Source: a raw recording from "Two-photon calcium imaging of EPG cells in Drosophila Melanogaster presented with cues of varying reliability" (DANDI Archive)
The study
The authors image EPG neurons, the head-direction (compass) cells of the Drosophila central complex, while flies get visual and wind cues of varying reliability. They ask how cue reliability shapes the head-direction signal and how cues are combined and learned.

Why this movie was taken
It is one of many recordings, not chosen for what it shows. A head-fixed adult female (fly 30, 60D05/GCaMP7f) walks on an air-supported ball while a bright stripe rotates around her in open loop, independent of her turns; stripe speed, direction and position are not in the file. GCaMP7f brightens with calcium, a proxy for activity. The protocerebral bridge runs across the frame; each half maps the full circle of directions. Top: fluorescence, mean of 12 planes, so depth is lost. Bottom: rise above each pixel's 20th percentile in this clip; leftover brain movement also shows there. 138 frames, two volumes averaged each, about 0.22 s apart, 0 to 29.88 s; motion-corrected in plane, smoothed, fixed contrast, no bleaching correction. Scale not recorded; view rotated, possibly mirrored. Logged ball heading stays within about 52 degrees of its start until 14 s, then drifts, with reversals, to -286 degrees at 27 s.

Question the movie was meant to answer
How is EPG activity distributed along the bridge over time while the stripe rotates, and does it relate to the fly's own turning?

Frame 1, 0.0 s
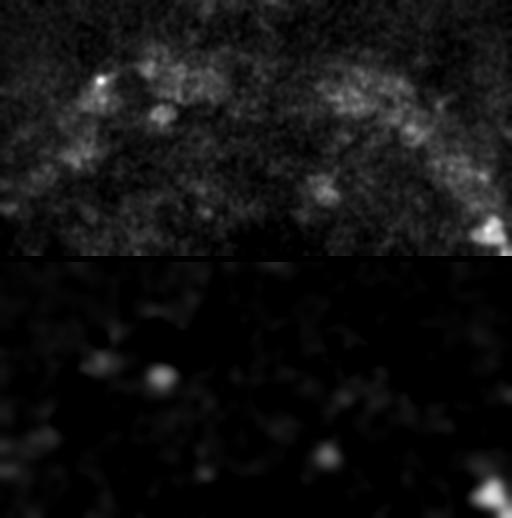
EPG neurons are the fly's compass cells. From other work, each takes input in the ellipsoid body, where ring neurons deliver visual and wind cues, and sends its axon to one glomerulus of the protocerebral bridge. Recurrent excitation and broad inhibition, partly through Delta7 neurons in the bridge, favor a single bump of activity; PEN neurons push it around when the fly turns. Because each half of the bridge maps the whole circle, one heading should appear as two matched peaks, one per half, moving together. Here the stripe turns regardless of the fly's turning, so visual input and self-motion can disagree, and the bump's path could show which one the network follows.

The compass cannot be read at this first moment. GCaMP7f outlines both arms of the bridge in patchy, glomerulus-scale signal, but the rise above baseline is nearly absent along the arch. The strongest rises are compact spots below the arch and beyond one arm's lateral end, probably labeled cell bodies or fibers outside the neuropil. Another recording from this fly opens with the same spots and outline and loses them within one sample, so the imaging depth has probably not settled yet. The missing bump is therefore no evidence that the EPG population is quiet.

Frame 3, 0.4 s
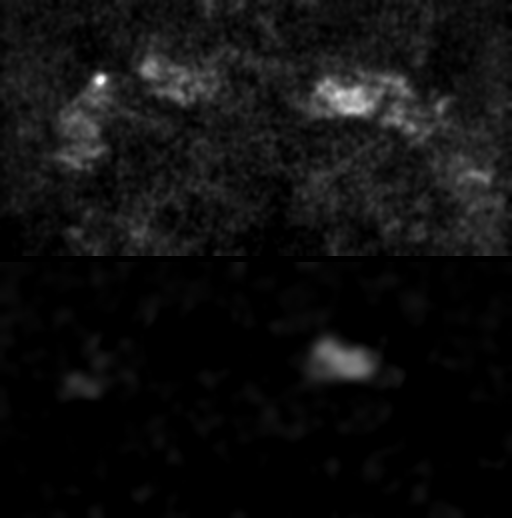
The compass now shows a bump. EPG axons in the inner part of one arm, close to the midline, carry a clear GCaMP7f rise that is present at 0.2 s and stronger at 0.4 s, spanning perhaps two or three glomeruli. A weaker patch sits far out along the other arm and stays there as well. That pairing fits one heading: in other work both halves of the bridge map direction in the same left-to-right order, so an inner peak in one arm should match an outer peak in the other. Neighboring glomeruli stay near baseline, as expected if broad inhibition confines the activity.

The compact spots vanished together within one frame while the arms also changed outline, which fits the imaging depth settling at the start of the recording rather than cells falling silent. The bump may therefore already have existed at 0.0 s. Its position barely shifts from 0.2 to 0.4 s, too briefly to separate stripe from self-motion.

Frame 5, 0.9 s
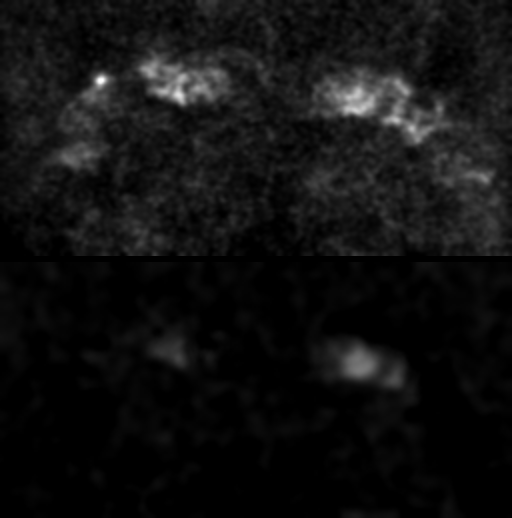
The bump is probably moving along the bridge, with one side handing activity to neighboring EPG cells. In the arm with the stronger peak, the axons nearest the midline lose their GCaMP7f rise while those next to them stay active. A farther lateral shoulder appears at 0.7 s and persists at 0.9 s. In the other arm the outermost patch has faded by 0.7 s, and a weak one appears at 0.9 s nearer the midline. One peak moving outward while its partner moves inward is what a shared heading map predicts, and it strengthens the earlier pairing.

The match is imperfect: the weaker peak vanishes and reappears farther along rather than sliding, probably because it crosses a stretch where GCaMP7f signal is faint. Calcium decay probably also makes the trailing edge linger. The shift amounts to one glomerulus in the first arm and perhaps two in the other, or roughly 45 to 90 degrees in the usual map. Logged heading changes by only about 11 degrees in the first second, so the stripe is already the likelier driver.

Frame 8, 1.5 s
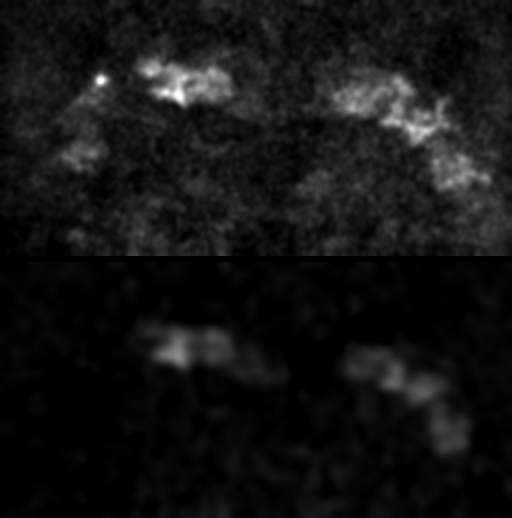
The compass bump keeps travelling along the bridge, now clearly in both halves. In the arm it entered near the midline, EPG axons are recruited in lateral order: a third patch joins at 1.1 s, and a fourth, near the arm's outer end, appears faintly at 1.3 s and strengthens by 1.5 s, while the innermost axons return to baseline. In the other arm the once-weak partner strengthens, spreads to its medial neighbor and sends a faint edge toward the midline. This continuous spread strengthens the shared-map reading and suggests its earlier jump crossed a dim stretch of that arm.

Activity is also wider, with a lower peak in the first arm. Slow calcium decay and frame averaging probably leave a trail behind a moving bump, although weaker cue drive could also broaden it. If patches approximate glomeruli, the leading edge advanced roughly 90 degrees in 0.6 s. The bump's center moved less, so the modest logged turning favors the stripe without excluding self-motion.

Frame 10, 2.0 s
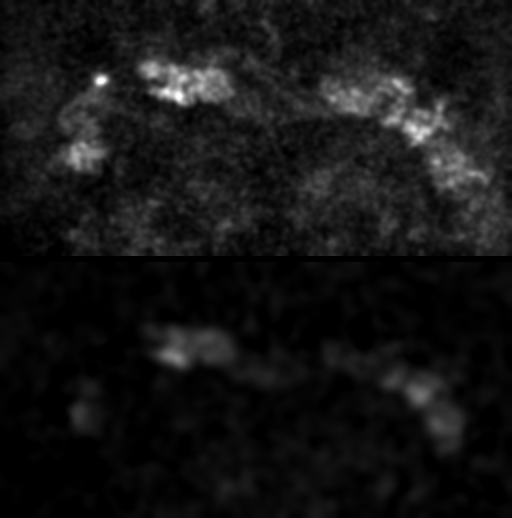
The EPG bump probably keeps moving the same way, and its leading edge may be wrapping around the heading circle. In the arm where activity has been spreading outward, the inner axons lose most of their GCaMP7f rise by 1.7 s, leaving the middle and outer ones active. In the other arm, the weak medial edge reaches farther toward the midline, but the strong patches behind it stay put, so the partner's movement is less convincing.

Axons at that second arm's lateral end begin to rise faintly at 1.7 s and are clearer at 2.0 s, when a faint rise also returns near the midline in the first arm. Similar places were paired at 0.4 s, as expected if activity leaving one end of each map re-enters at the other. The bridge keeps its outline and place in these frames, so a depth shift is an unlikely cause. The lingering patches may reflect calcium decay or a broad bump; a complete turn is not established.

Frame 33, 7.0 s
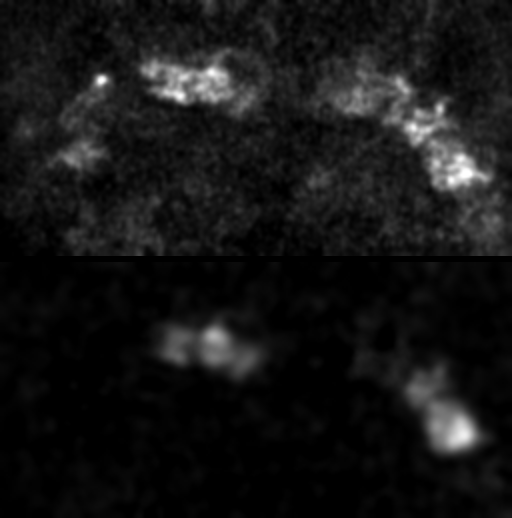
The compass is circling its map. Within 5.0 to 7.0 s, the bump makes about one full turn, settling what was uncertain at 2.0 s. EPG axons at the lateral end of the first arm and near the midline of the second are active at 5.0 s and again at 7.0 s. In between, activity re-enters at the opposite ends by 6.1 s, then travels outward in the first arm and toward the midline in the second, as two copies of one heading map predict.

Logged heading stays within about 52 degrees of its start here, so turning cannot account for a whole circle. The rotating stripe is the likely driver, presumably through ring neurons.

The first arm looks stepped: its outer axons stay tall and narrow from about 5.2 to 5.7 s, then activity shifts and broadens by 6.1 s. The bump does not stop, however, because over the same half second the second arm's activity edges toward the midline and its lateral axons begin to rise. Bright glomeruli separated by faint ones probably make a moving bump look held, and calcium decay broadens its transit. A brief real slowing, from attractor persistence, an uneven visual map or changing stripe speed, remains possible.

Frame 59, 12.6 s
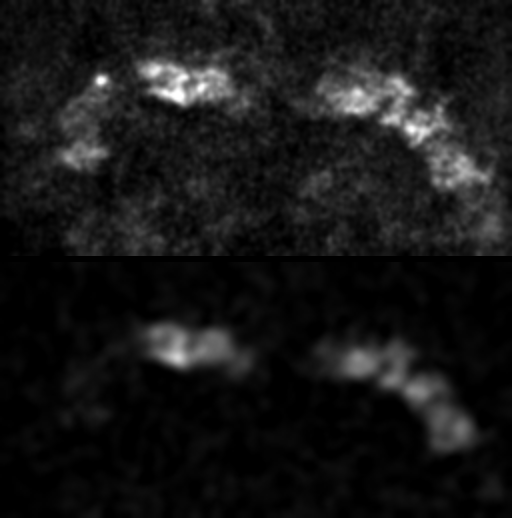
The compass keeps circling its map in the same direction at nearly the same pace. From 10.7 to 12.6 s the EPG bump makes about one turn in roughly 1.9 s, and returns to a similarly broad state. Logged heading still stays within 52 degrees of its start, which strengthens the case for stripe drive over self-motion.

The uneven look also recurs. GCaMP7f is strong and narrow in the first arm's lateral axons from 10.9 to 11.3 s, then in its inner axons from 11.8 to 12.2 s, before spreading thinly through four patches by 12.6 s. These strong phases come about 0.9 s apart, almost half a turn, so they mark nearly opposite headings, and the second arm's activity keeps traveling between them. A pattern repeating at fixed places makes random changes in stripe speed less likely; uneven GCaMP7f among glomeruli, an uneven visual map or position-dependent stripe motion could each produce it.

At 11.3 s the second arm's outermost axons are active about 0.3 s, or 55 degrees, before the first arm's inner patch. The known half-glomerulus offset between the two maps is only 22.5 degrees [PMC9477501], too small for this lead. The second arm's next axons inward rise together with the first arm's inner patch, so the true partners of the outermost axons are probably faint glomeruli closer to the midline.

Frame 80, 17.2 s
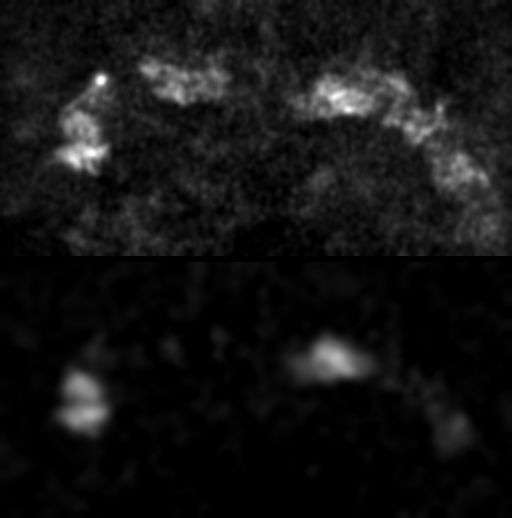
The compass is still circling its map in the same direction, and a turn of the EPG bump takes about 1.7 to 1.9 s, close to the earlier pace. Logged heading starts drifting after 14 s, by about 80 degrees to 17 s, but that is only about 27 degrees per second against the bump's roughly 190, so stripe drive remains the better explanation. A small self-motion contribution would be hard to see.

GCaMP7f is again tall and narrow in the first arm's inner axons from 15.5 to 15.9 s, thins across the middle axons, then gathers laterally from 16.6 to 17.0 s before activity reappears in the inner axons at 17.2 s. This lateral peak is clearly weaker than the earlier ones, about two thirds of the pulse at 15.0 s. Activity summed over the bridge barely drops, and the second arm's lateral axons never return to baseline between 15.3 and 17.0 s. The bump has therefore broadened more than it has weakened on this turn. A conflict between stripe and self-motion could broaden it, but one turn is too little to assign a cause.

The second arm's outermost axons again peak before the first arm's inner ones, at 15.3 and 17.0 s.

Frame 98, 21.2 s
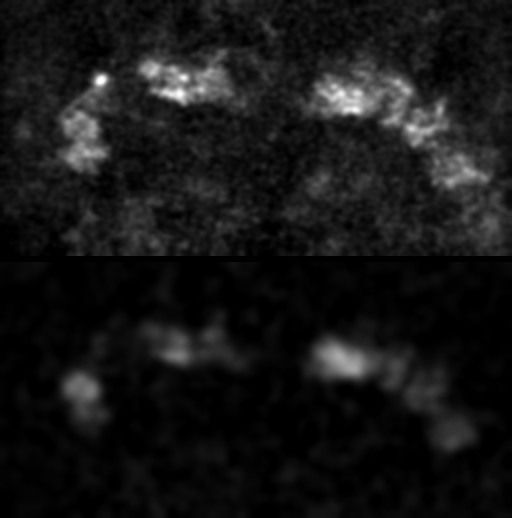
The compass keeps its direction, order and pace while logged heading changes by only about 11 degrees net between 19 and 21 s, so stripe drive still explains the path best. From 19.2 to 21.2 s the EPG bump makes about one turn, and it ends near the re-entry stage seen at 17.2 s, which fits two turns of about 2 s each. Peak GCaMP7f shows no obvious loss, so the circuit is not visibly tiring.

The first arm still shows holds and steps. Its inner axons stay strongly active from 19.2 to 19.8 s, then the peak shifts to the lateral axons between 20.1 and 20.5 s and stays there to 20.9 s. Meanwhile the second arm's activity moves on toward the midline, so part of the stepping probably reflects uneven signal among the first arm's glomeruli.

Re-entry at 21.2 s is weak and spread along both arms; calcium decay and frame averaging could blur this handover. The second arm's outermost axons again lead, from 20.7 s, by about 0.4 s. That is about three times what the half-glomerulus offset between the maps would give at this speed, so faint partner glomeruli near the midline of the first arm remain the likelier reason.

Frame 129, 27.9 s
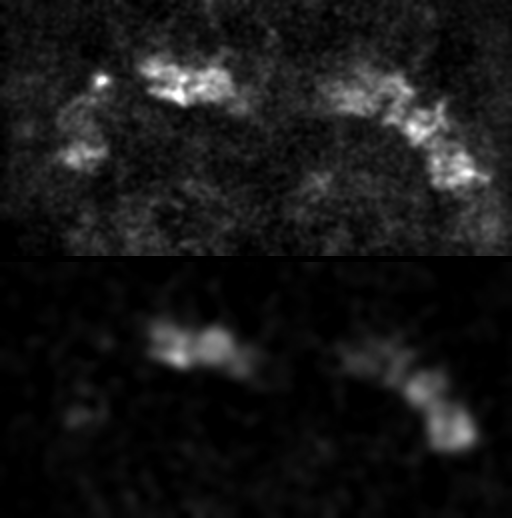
The compass still circles in its usual direction, with no visible loss of peak GCaMP7f. From 26.0 to 27.9 s the EPG bump makes roughly one turn, ending slightly beyond its starting phase, so the turn takes a little under 2 s. By 27 s logged heading has drifted to -286 degrees, less than one circle in 13 s, so turning cannot pace the bump and stripe drive remains the best explanation.

The first arm's lateral axons hold strong, narrow activity from 26.2 to 26.6 s, and its inner axons are strong by 27.0 s. Activity then spreads through the middle axons at 27.5 and 27.7 s, reaching the lateral ones by 27.9 s. The two strong phases again come about 0.9 s apart, nearly half a turn, so they do not form one favored sector of headings. Two better-driven sectors are possible, but the faint stretch of bridge between them, near the midline, makes uneven signal among glomeruli the simpler reading. The second arm's outermost axons again rise about 0.4 s before the first arm's inner patch, from 26.4 s, while its next axons inward rise with that patch, as one shared map with some faint glomeruli would give.

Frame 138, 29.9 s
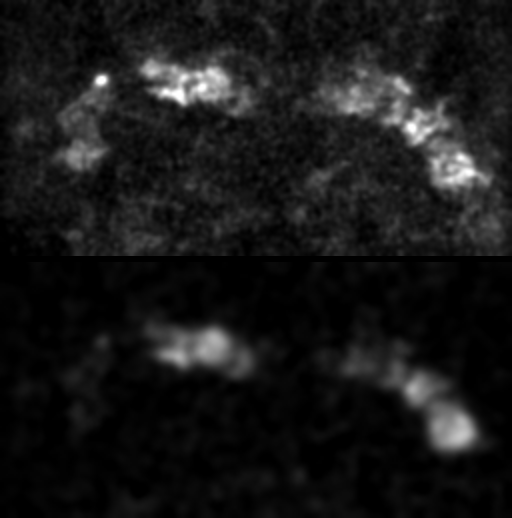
The compass completes one more lap in its usual order, and EPG activity at 29.9 s nearly matches that at 27.9 s, so the turn again takes about 2 s. The first arm's lateral axons hold a narrow, strong GCaMP7f rise at 28.4 and 28.6 s. Its inner axons take over by 28.8 s and peak at 29.2 s, then activity travels outward by 29.9 s. The second arm's outermost axons again rise early, by 28.4 s, while its medial activity fades.

The strong phases of the first arm again lie almost half a turn apart. At 29.2 s, while the first arm's inner axons peak, the second arm is only moderately active and spread out. Stronger visual drive at one heading should raise both copies of the bump, so uneven GCaMP7f or EPG axon signal among glomeruli probably contributes.

Across the clip, paired bumps keep circling whether logged heading is nearly steady or drifting. The stripe therefore remains the likely pacemaker, although without its position this is inferred.

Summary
EPG neurons hold a heading estimate as a bump of activity, which appears as two matched peaks, one in each half of the bridge. The view at 0.0 s is unreadable, probably because imaging depth had not settled. By 0.4 s paired GCaMP7f peaks are visible, and by 1.5 s both have moved the same way, as copies of one heading map should. The bump then circles in one direction to the end: outward in one arm, toward the midline in the other, re-entering at the opposite ends. Activity along the bridge roughly doubles over the first two laps, then holds with no lasting decline. Laps take 1.90 s and stay within 0.1 s of a steady beat, so the bump makes about fifteen and a half laps at about 190 degrees per second. Known recurrent excitation and broad inhibition probably keep the bump together, while visual input through ring neurons probably moves it.

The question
The movie answers most of it. Distribution is clear: EPG activity forms paired, traveling peaks (1.5, 7.0, 21.2 and 29.9 s), sometimes narrow, sometimes spread over several glomeruli. Turning does not pace them, because the bump laps repeatedly while logged heading stays within 52 degrees before 14 s. If the later drift to -286 degrees had added fully to the bump, it would have gained or lost about 0.8 lap by 27 s; instead less than about a tenth of the logged turning shows up in bump phase. Brief or small self-motion effects could be missed. Two comparisons support an outside pacemaker. In a second open-loop recording of this fly, the bump keeps the same period and, after 6 s, stays within about 20 degrees of this one's phase, although logged headings differ by up to 230 degrees. In another fly, activity repeats about every 1.9 s even while her logged heading is constant. The stripe is the likely driver, but without its position this remains inferred.

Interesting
1. The bump starts weak. Activity is low for the first lap or two here, and stays low longer in the fly's second recording, where she does not turn for the first few seconds and activity lingers in the middle of the arms. Onset of stripe motion or locomotor state could set this gain; low confidence. Compare onset with ball speed over many trials. The weak lateral pulse near 17 s is different: total activity holds, so the bump broadened on that lap, perhaps through cue conflict.

2. The first arm looks stepped. Its lateral and inner patches are strong in turn, about 0.9 s or nearly half a lap apart, so they mark almost opposite headings, while the second arm keeps moving between them. Faint glomeruli near the midline probably cause much of this, and they are also faint in this fly with wind as the only cue. Uneven visual drive remains possible; normalize glomeruli, reverse the stripe and vary its starting position.

3. The second arm's outermost axons rise about 0.4 s, or 70 degrees, before the first arm's inner patch. The half-glomerulus offset between the maps is 22.5 degrees [PMC9477501], worth about 0.12 s, so it does not explain the lead. The second arm's next axons rise with that patch, so faint partners near the midline are likelier, with moderate confidence. Slow or reversed rotation should preserve a spatial cause but change a fixed delay's apparent angle.

